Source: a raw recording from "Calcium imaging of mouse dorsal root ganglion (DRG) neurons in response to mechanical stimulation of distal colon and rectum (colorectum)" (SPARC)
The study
The authors image calcium in mouse dorsal root ganglia (DRGs) kept ex vivo and still connected to the colorectum, to map sensory neurons responding to mechanical and chemical stimulation of the gut. VGLUT2 sensory neurons express GCaMP6f (brighter when calcium rises).

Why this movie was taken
It is one of many recordings collected across ganglia and mice, not chosen for what it shows. It is an L5 DRG of mouse 20200828 (zymosan group; sex and age not given). The stimulus, read from the file name, is probably graded colorectal distension (steps from 15 to 60 mmHg); onset times are not recorded. Only a small share of a ganglion's neurons serve the colon. Left: widefield GCaMP6f fluorescence, reduced in size. Right: the same field, aligned, showing each spot's rise over baseline relative to its surroundings (black none, white 6%), lightly smoothed in space and time, with one contrast throughout. The right panel hides changes shared by the whole field; focus shifts, movement or debris can light it up, and rings or crescents during shifts are probably dust. The 175 frames are one in 7 of 1225, so brief events can be missed. No time stamps or scale; complete recordings of this series last about 30 to 35 s.

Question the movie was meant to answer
Do any neurons in this ganglion change their calcium signal during the probable distension, and if so where and when?

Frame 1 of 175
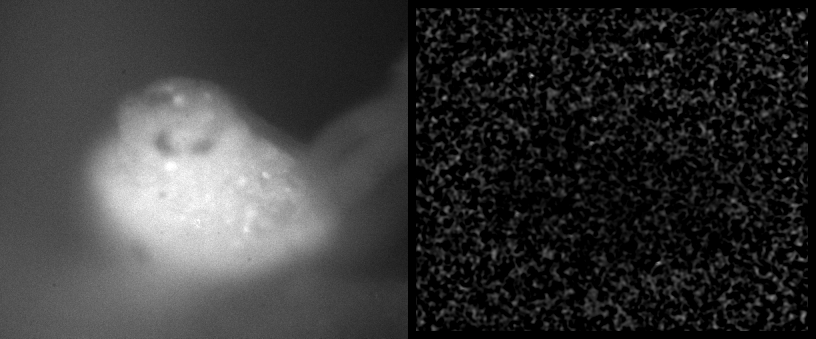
This L5 dorsal root ganglion holds the cell bodies of sensory neurons whose axons split, one branch running to the periphery and the other to the spinal cord. A few of them probably supply the colorectum, which is still attached. When the gut wall stretches, mechanically gated channels in the endings of such afferents depolarize them and spikes travel toward the cord. Spikes that also invade the soma open voltage-gated calcium channels, and the calcium binds GCaMP6f in VGLUT2 neurons, so a responding soma should brighten quickly and fade over a second or so as calcium is pumped out and stored. The probable distension steps test which somata fire and at what load; zymosan, an inflammatory agent, is used in other work to sensitize these afferents.

At this moment the ganglion appears to be at rest. Its body glows diffusely from many overlapping, out-of-focus cells and tapers toward a dimmer nerve or root. Scattered bright somata, clustered toward that tapered end, probably hold more indicator or more resting calcium; brightness alone does not show firing. The rise-over-baseline map holds only fine speckle, weaker over the bright ganglion where relative photon noise is lower, and no soma-sized rise stands out.

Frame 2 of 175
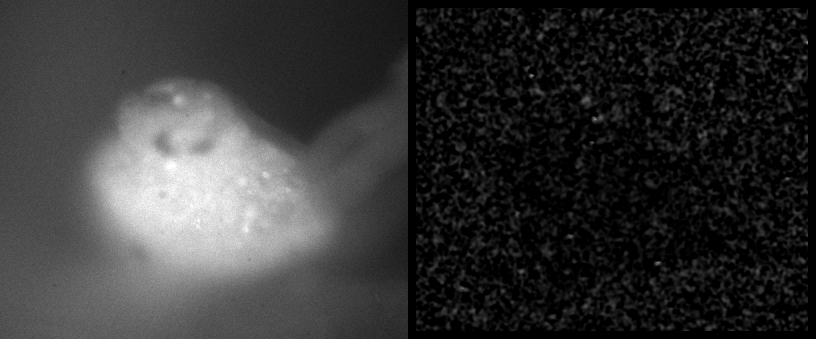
The ganglion's neurons still look quiet, with no soma showing a calcium rise that clearly exceeds the noise. The sampled frames are probably about 0.2 s apart, long enough for GCaMP6f to brighten if a burst of spikes had reached a soma, yet the bright cell bodies near the tapered end keep the same intensity and place. Either the distension has not begun, or the gut wall is not yet stretched enough to drive these afferents, or the few colonic neurons lie out of focus.

The one place to watch is the bright soma at the tip of the ganglion's narrower upper lobe, where a faint patch now sits in the rise map. It is barely above the surrounding flicker and could equally be a tiny shift of a bright cell's edge; a real transient should strengthen or persist over the next frames. The speckle has dimmed across the whole field, which is noise averaging and not falling calcium.

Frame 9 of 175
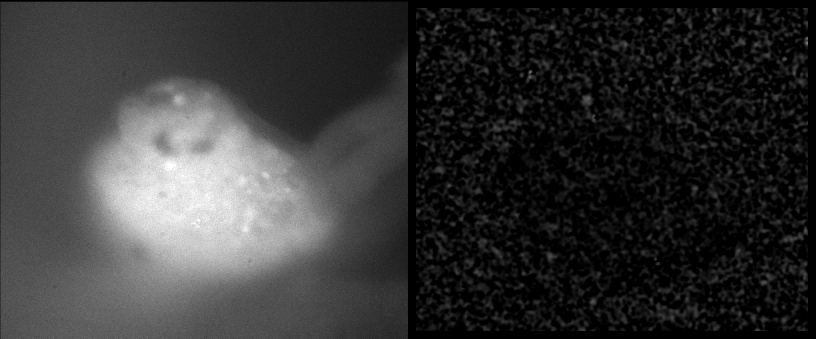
The ganglion is pulled slightly out of place at the end of this interval, probably by the first distension step, and no soma has yet answered. The tissue slides against fixed dust by about a quarter of a soma's width within one or two sampled frames, about 1.4 s into the recording. Recordings of this series made with distension show the same abrupt pull on the ganglion, and the group's published preparation drives the colon with computer-controlled pressure steps of 5 s each (PMC6513768), so the filling gut probably tugs on its attached nerve. The pull marks the likely stimulus but does not give its pressure.

The soma at the tip of the upper lobe is 2 to 3% brighter than its usual level, a compact cell-sized patch that was there before the pull. A steady weak elevation without onset fits slow clearance of earlier calcium, bleaching of a bright superficial cell or a small focus difference better than a stretch-evoked burst. No group of afferents is recruited.

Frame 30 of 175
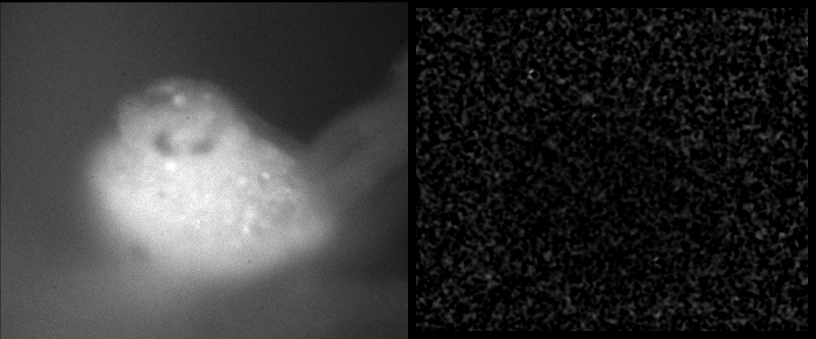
The ganglion is held in its displaced position throughout these roughly 4 s, as expected if the gut is held at the first pressure, and no soma shows a convincing calcium transient. If this is the lowest step of the graded series, silence would fit L5 well: in an earlier study only 0.9% of recorded colorectal afferents lay in this ganglion, and all seven needed more than the lowest pressure (PMC6513768). Sparse spikes could still go undetected under the haze of out-of-focus cells.

A very faint, cell-sized brightening of under 1% appears in the blunt half of the ganglion just after the pull and fades in about 1 s. It may be a deep, defocused neuron firing briefly, but it is too weak to separate from a small focus change.

The soma at the tip of the upper lobe slowly loses its small elevation without any renewed rise. Bleaching, focus or residual calcium clearance could each do this. The clustered somata toward the tapered end keep their brightness, so they probably differ in indicator content or resting calcium and are not firing in bursts.

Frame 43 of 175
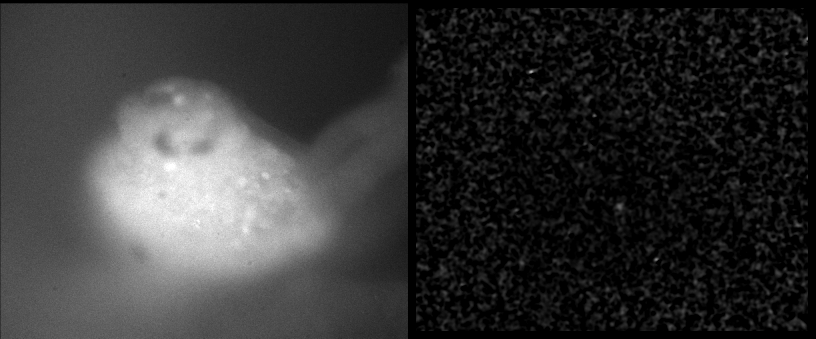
One neuron in the middle of the ganglion starts a calcium rise within about half a second of a second pull on the tissue. The ganglion first springs back to its rest position, stays there for about 1.6 s, and is then drawn out again by nearly half a soma's width, farther than before. A release of pressure followed by a higher step would do this, and nothing fires detectably during the release.

The rising soma lies just on the blunt-end side of the bright cluster near the tapered end. Its compact patch was absent about 0.4 s earlier, sits where the background is quietest, and has no dust speck at its position. The cell is inconspicuous in the raw fluorescence, so it probably has low resting calcium or lies slightly deep. A few spikes invading the soma and opening its calcium channels would explain the onset, and the timing fits an afferent reaching its pressure threshold. One weak frame is not yet a response, though, and chance coincidence with a spontaneous burst is possible.

The soma at the tip of the upper lobe stays near its slowly falling level, and its other visible neighbours are quiet.

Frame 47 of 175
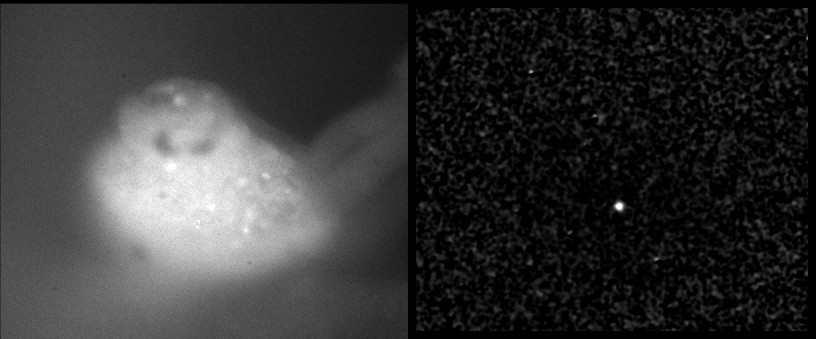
The neuron in the middle of the ganglion is now clearly raising its calcium while the tissue is held in its second displaced position. Its fluorescence climbs from about 2% to 6% over its neighbourhood in about 0.8 s, in a fixed, soma-sized patch. The same soma, barely visible before, now stands out in the raw fluorescence while nearby somata stay sharp and in place, which argues against a focus shift.

GCaMP6f responds to a single spike within roughly a tenth of a second, so a climb this long probably reflects repeated spikes adding calcium faster than the cell clears it. A colonic afferent crossing its pressure threshold would behave this way, since the rise began soon after the probable step, but spontaneous firing remains possible.

A second, weaker patch begins to form in the upper lobe beside a dark speck in the last frame or two. The tissue has not moved further, so movement explains it poorly, though it is still small. No other soma clearly joins in. Such sparse activity fits the scant colonic supply of L5, which held 0.9% of the colorectal afferents recorded in an earlier study (PMC6513768).

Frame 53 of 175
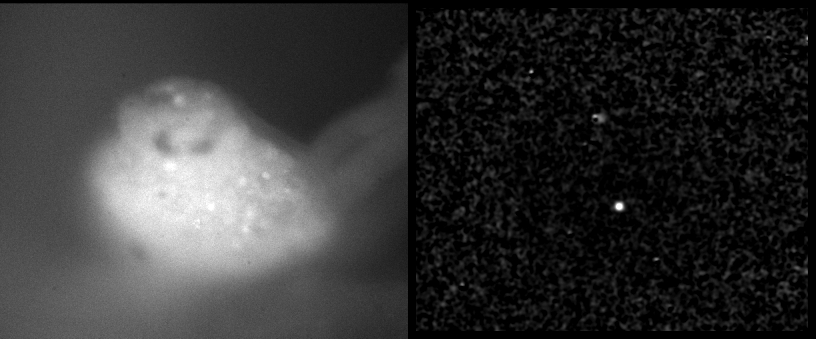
The active neuron in the middle of the ganglion holds its calcium on a plateau for about another 1.2 s while the tissue stays displaced. Its fluorescence is flat at 6 to 7% above its surroundings, neither climbing nor falling. Single-spike signals in DRG somata fade with a time constant of about 0.7 s even with the slower GCaMP6s (PMC5898788), so repeated spikes are probably replacing the calcium that pumps and stores remove; slow clearance from a large load could add to it. Maintained firing would suit a stretch afferent held under pressure.

A second neuron is probably joining it in the narrower upper lobe, beyond the dark markings. Its patch grows gradually to about 2% while the dust on the optics stays put, which movement would not produce. The speck lying over this soma hides part of it and leaves a crescent of the cell visible. It starts slightly later and climbs more slowly than the middle neuron, as expected if it fires at a lower rate, has a higher threshold or lies deeper. The other visible somata show no clear recruitment.

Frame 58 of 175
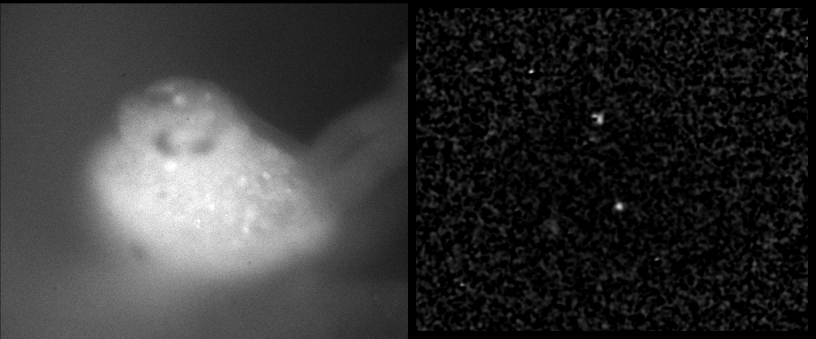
The active neuron in the middle of the ganglion begins clearing its calcium while the tissue is still displaced. Its rise falls from over 6% to about 4% in roughly 1 s, and the soma fades in the raw fluorescence too, while its neighbours stay sharp. The cell has probably slowed or stopped firing, letting pumps and stores outpace entry. Because the pull on the tissue has not been released, adaptation to a held stretch fits better than a drop in pressure; the end of a spontaneous burst remains open.

The neuron in the upper lobe keeps gaining calcium, to about 3%, as the middle one declines. Its patch is as wide as the middle soma once the overlying dark speck, which cuts it into a hook, is allowed for. Opposite time courses in two places under one steady displacement speak against movement and for two separately timed cells.

A very faint, cell-sized patch of under 1% appears in the blunt half of the ganglion during the last few frames, where an equally faint one appeared early in the recording. It might be a deep, defocused neuron firing a little, but it is barely above noise.

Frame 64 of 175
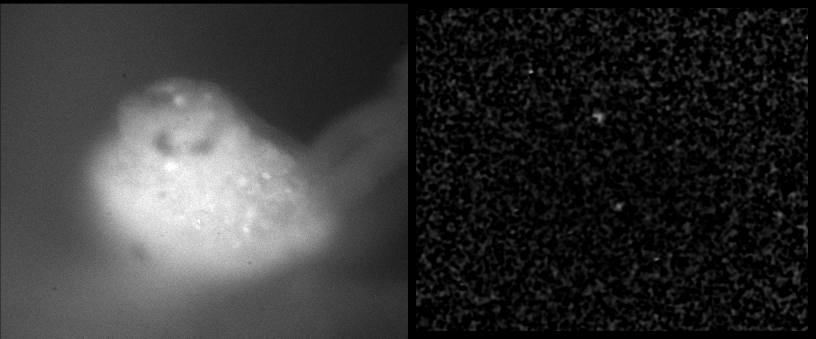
The neuron in the middle of the ganglion keeps clearing its calcium over roughly 1.2 s, and no second burst interrupts the fall. Its rise drops to about 2%, a weak, soma-sized residue, while the tissue is still held in its displaced position. Membrane and ER pumps remove calcium, mitochondria slowly release what they took up, and a few late spikes could stretch the fall further. Counting the earlier dimming, the decline has lasted about 2 s, longer than GCaMP6f alone usually needs after one spike, which supports a sizeable calcium load from repeated firing.

The upper-lobe neuron reaches its peak of 3 to 4% early in this interval, about 2 s after the middle cell's plateau began, and then starts to fall as well. Both cells therefore turn down before the pull is released, so if stretch drove them, their endings probably adapted or their firing ended during the hold.

The very faint patch in the ganglion's blunt half is gone within a few frames. It was too weak to tell a brief volley in a deep cell from noise. No other soma responds.

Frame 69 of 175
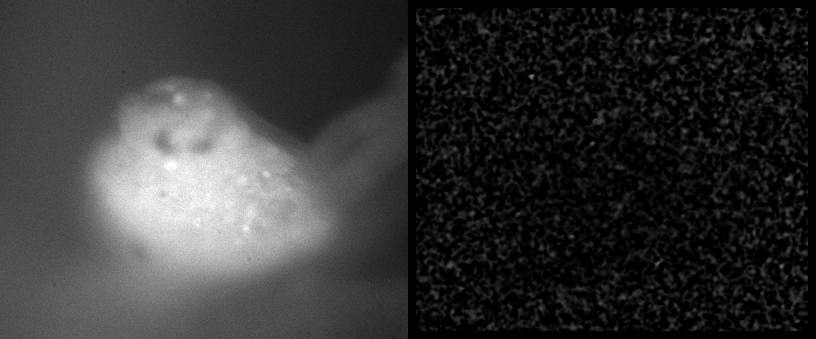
The tissue springs back at the start of this interval, as a release of pressure would allow, and the neuron in the middle of the ganglion nearly finishes clearing its calcium. Its residue falls from about 2% to 1% and then can hardly be told from noise, while nearby somata stay in place. From the first hint of a rise, this transient has lasted about 5 s, nearly the length of the displacement it accompanied. Its fall was well under way before the release, however, so the release cannot have started it.

The upper-lobe neuron also fades, slightly later than the middle one, to about 1%. Its patch dims from a cell-sized shape, without vanishing at the moment the tissue moves, which fits calcium clearance better than tissue settling back. No other neuron takes over, and neither cell fires a new burst on release. If either is a colonic afferent, later pressure steps might recruit it again; spontaneous activity need not follow them.

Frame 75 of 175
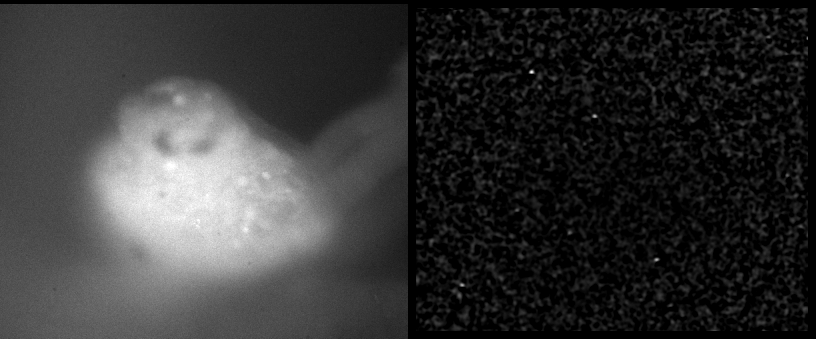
The ganglion is pulled out of place for a third time, farther than before, and no neuron answers at once. The shift comes about halfway through the interval, roughly 1.6 s after the previous release, and reaches about half a soma's width. Several pinpoint glints appear together, most of them on dark specks outside or at the edge of the ganglion; they are smaller than a soma and share one onset, so they report the pull and not neurons being recruited. A third, higher distension step is the likeliest cause.

The middle neuron loses its last trace of calcium and shows no second rise, although its first transient began within about half a second of the previous pull. The upper-lobe neuron is back near baseline too, with only the bare glint of the speck over it. The clustered somata toward the tapered end gain no calcium. A response with a longer delay could still follow.

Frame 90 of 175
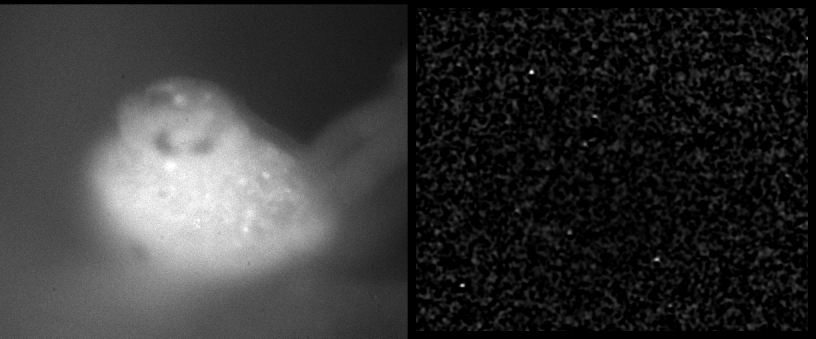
The ganglion is held in its third displaced position for these roughly 3 s, and neither neuron that was active before fires again. The middle neuron and the upper-lobe neuron stay within noise of baseline, and the clustered somata show no soma-sized increase. If this is a higher pressure, a simple stretch threshold would predict renewed firing. In the group's earlier study high-threshold afferents answered 30, 45 and 60 mmHg alike (PMC6513768), so these cells do not behave like that class here. Adaptation or desensitization after the first burst could silence them, but so could a first burst that was spontaneous.

The faint site in the blunt half brightens by under 1% early in the interval, without a clear onset or decay. A deep neuron firing sparsely is possible, but focus changes of this size cannot be excluded. The pinpoint glints on specks persist at fixed places and neither grow to soma size nor decay like a calcium signal, so they only report the held displacement.

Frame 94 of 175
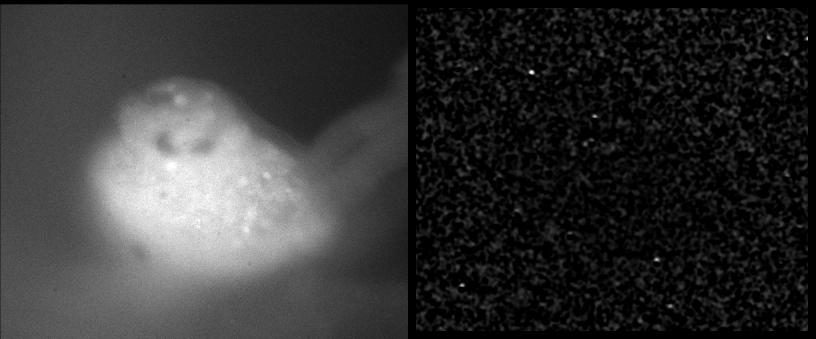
The ganglion's neurons remain quiet over about 0.8 s while the tissue is still held in its third displaced position. The middle and upper-lobe neurons stay at baseline, so neither transient has a successor, and the clustered somata hold their intensity. If the gut is still distended, the stretch is not driving detectable firing in any of these cells.

A very faint, diffuse patch is visible again in the blunt half of the ganglion in the last few frames. It sits at the same cell-sized place as the earlier faint ones there, which makes pure noise less likely: a deep, defocused neuron firing at a low rate would recur like this. The patch is under 1%, however, and never shows the clean rise and fall of the middle neuron, so it remains a candidate only. The pinpoint glints persist, with faint new ones beyond the ganglion where no somata lie, which fits movement and not neuronal activity.

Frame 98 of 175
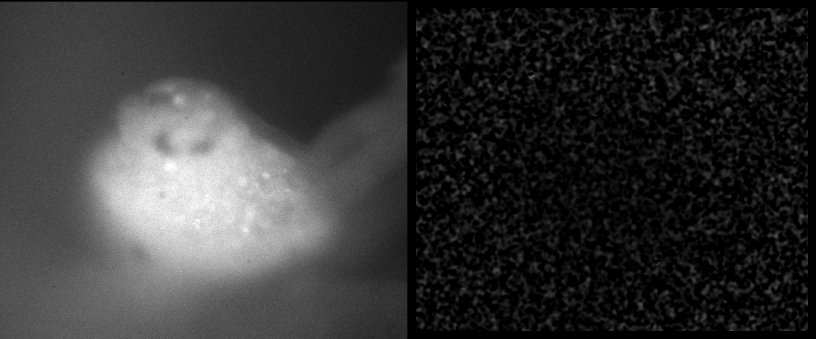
The tissue springs back from its third displacement, about 5 s after it began, and its neurons stay at rest. The pinpoint glints on specks fade together over two or three frames and are almost gone, and no soma brightens as they do. Their shared loss, inside and outside the ganglion, shows movement and not calcium clearance. A displacement of this fixed length fits a timed pressure step being released better than random bath flow or drift.

The very faint patch in the blunt half does not strengthen and is lost within the frames of the return. A weak deep neuron could have stopped firing on release, but the coincidence with the movement makes a focus change an equally good reading. The middle and upper-lobe neurons stay at baseline, so neither the start nor the end of this probable step drove detectable firing in them.

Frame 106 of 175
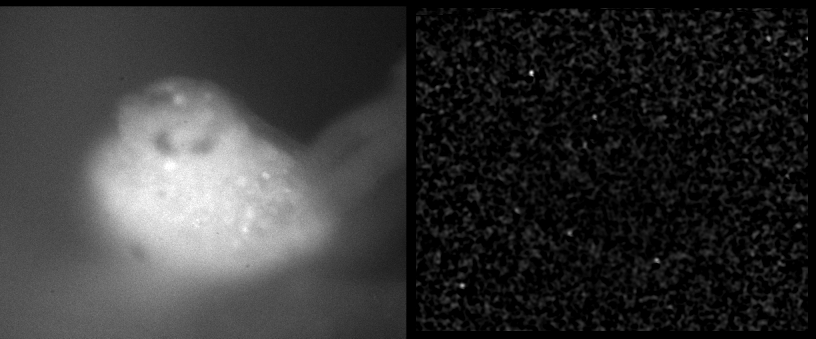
The ganglion is pulled out of place a fourth time at the end of this interval, and its neurons have been silent through the preceding rest of about 1.6 s. This is the largest shift, about three quarters of a soma's width. Several pinpoint glints appear together, both over the ganglion and well outside it, smaller than a soma and with one onset, as expected when the aligned tissue moves against fixed dust.

The four pulls come about 6.6 s apart and each is larger than the last. A regular series of growing displacements points strongly to the graded distension itself, stretching the colon further each time and tugging its nerve; spontaneous contractions or bath flow would hardly keep that order. The pull can therefore serve as an approximate stimulus marker, although pressure was not logged.

The middle and upper-lobe neurons remain at baseline, and the clustered somata gain no calcium. With so little time since onset, an afferent response could still follow.

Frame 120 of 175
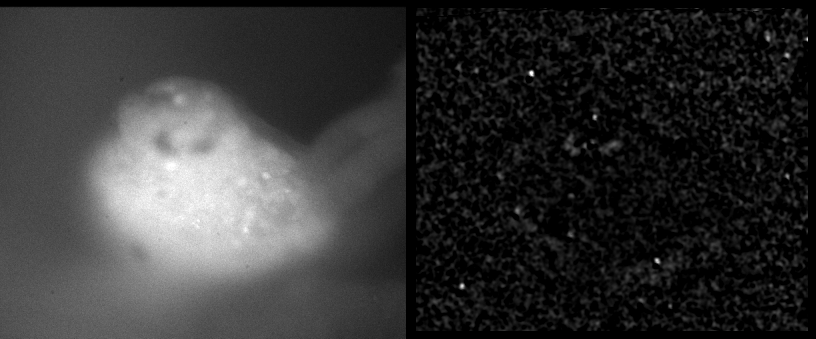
The ganglion's neurons do not answer the fourth and largest displacement: over about 2.8 s after it began, no soma shows a calcium transient. Spikes reaching a soma should raise GCaMP6f well within that time, so this probable pressure step drove no detectable firing in the cells in focus. The middle and upper-lobe neurons, both active during the second displacement, stay at baseline. If they are colonic afferents, they do not simply follow load; adaptation, desensitization or an earlier burst unrelated to stretch would each explain it.

Two faint patches appear within about half a second of the shift and persist, but they lie on the paired dark markings, with weaker streaks along the ganglion's blunt-end margin. Signal on dark structures and tissue edges, alongside persisting glints on specks, fits the ganglion sliding or tilting slightly. A deep neuron beneath a marking is possible, but would not explain both patches and the margin together.

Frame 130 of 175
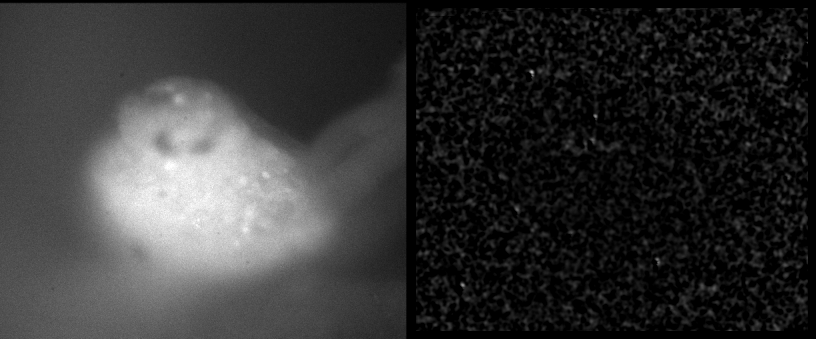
The ganglion slips most of the way back at the end of this roughly 2 s interval, and its neurons still show no calcium transient. The patches on the paired dark markings persist almost unchanged, then collapse to a trace between the last two sampled frames, together with the glints on specks and the streaks along the blunt-end margin. A shared loss this quick is faster than the middle neuron's clearance and spans places without somata, which strengthens the movement reading and makes a deep responding neuron under a marking unlikely.

This displacement lasted about 4.8 s, like the three before it, which fits four timed pressure steps of about 5 s. The middle neuron, the upper-lobe neuron and the clustered somata stay at baseline. Only the second displacement has coincided with clear neuronal firing, so the visible cells do not encode the size of the stretch in any graded way.

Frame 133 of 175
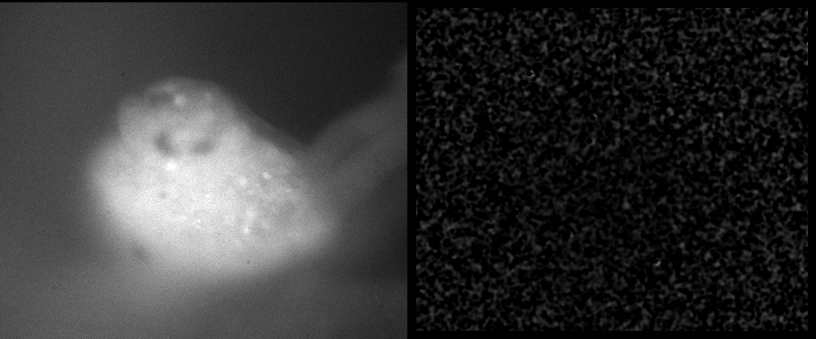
The ganglion's neurons stay at rest for another 0.6 s or so after the probable release of the last pressure step. The tissue is still up to a quarter of a soma's width from its original place and creeps back slowly, as a stretched gut and nerve would while they relax. The last trace over the paired dark markings disappears within about two sampled frames, and the glints on specks shrink to a few faint points. The map's temporal smoothing can account for this short lag, so it need not reflect calcium clearing from a cell.

No soma-sized rise remains in the markings' place, which again fits movement and not a responding neuron beneath them. The middle neuron, the upper-lobe neuron and the clustered somata all stay at baseline, so no visible neuron has yet fired detectably on release, although the interval is short and sparse spikes could be missed.

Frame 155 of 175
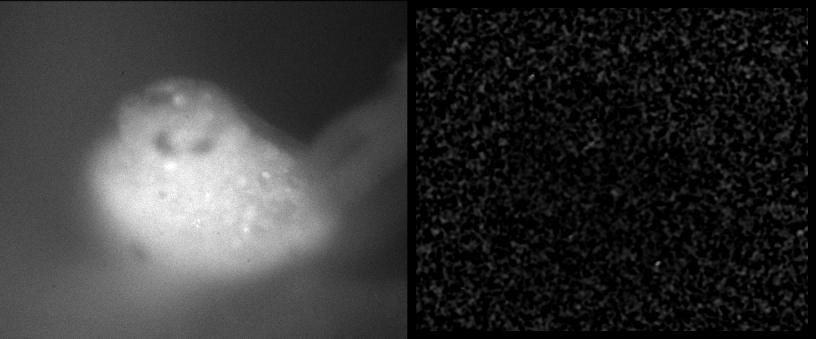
The ganglion's neurons stay at rest for roughly another 4.4 s, well beyond the time GCaMP6f would need to report a burst. The middle and upper-lobe neurons show no second transient, and the clustered somata gain no calcium. The end of the fourth and last probable pressure step was therefore not followed by detectable firing in these cells, and no long after-discharge appears.

The tissue keeps creeping back toward its original place for the first 2 to 3 s. A very faint patch between the paired dark markings comes and goes over this interval and is weak again by the end, without the steady climb and decay of the two neurons' transients. Faint rims around the upper lobe and along the attached nerve change with it, so residual movement or a slight tilt is the likelier cause, though sparse spikes in a deep soma cannot be ruled out. The few remaining pinpoint glints stay on fixed specks.

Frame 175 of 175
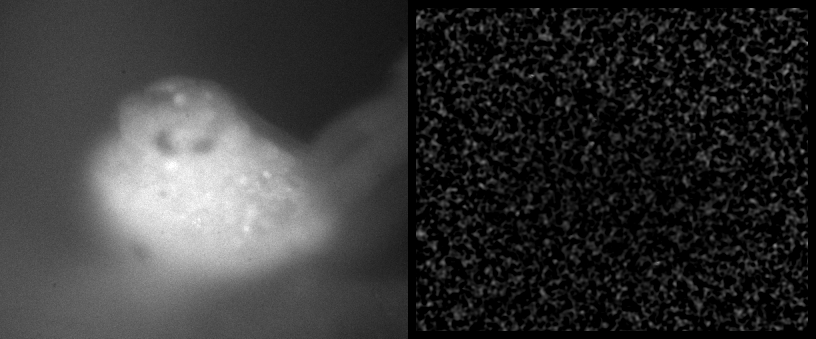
The ganglion's neurons remain at rest for the last 4 s or so, and the recording ends without a second transient in the middle or upper-lobe neuron or any recruitment among the clustered somata. The faint patch between the dark markings flickers early on and is gone at the end. With no steady rise or decay, it still fits residual movement better than a firing soma. The stronger speckle in the last frame covers the whole field, as expected where temporal smoothing has fewer frames to average, so it is not a calcium rise.

Overall, two somata raised their calcium, both during the second of four displacements that probably mark the distension steps. The middle one rose first and strongly, for about 5 s; the upper-lobe one followed more weakly, partly hidden by a speck. Both were probably driven by repeated spikes. They could be colonic afferents that answered one step and then adapted, but their silence during larger displacements leaves spontaneous firing open. A deep cell in the blunt half may have fired weakly, and afferents that fired sparsely or lay out of focus could have been missed.

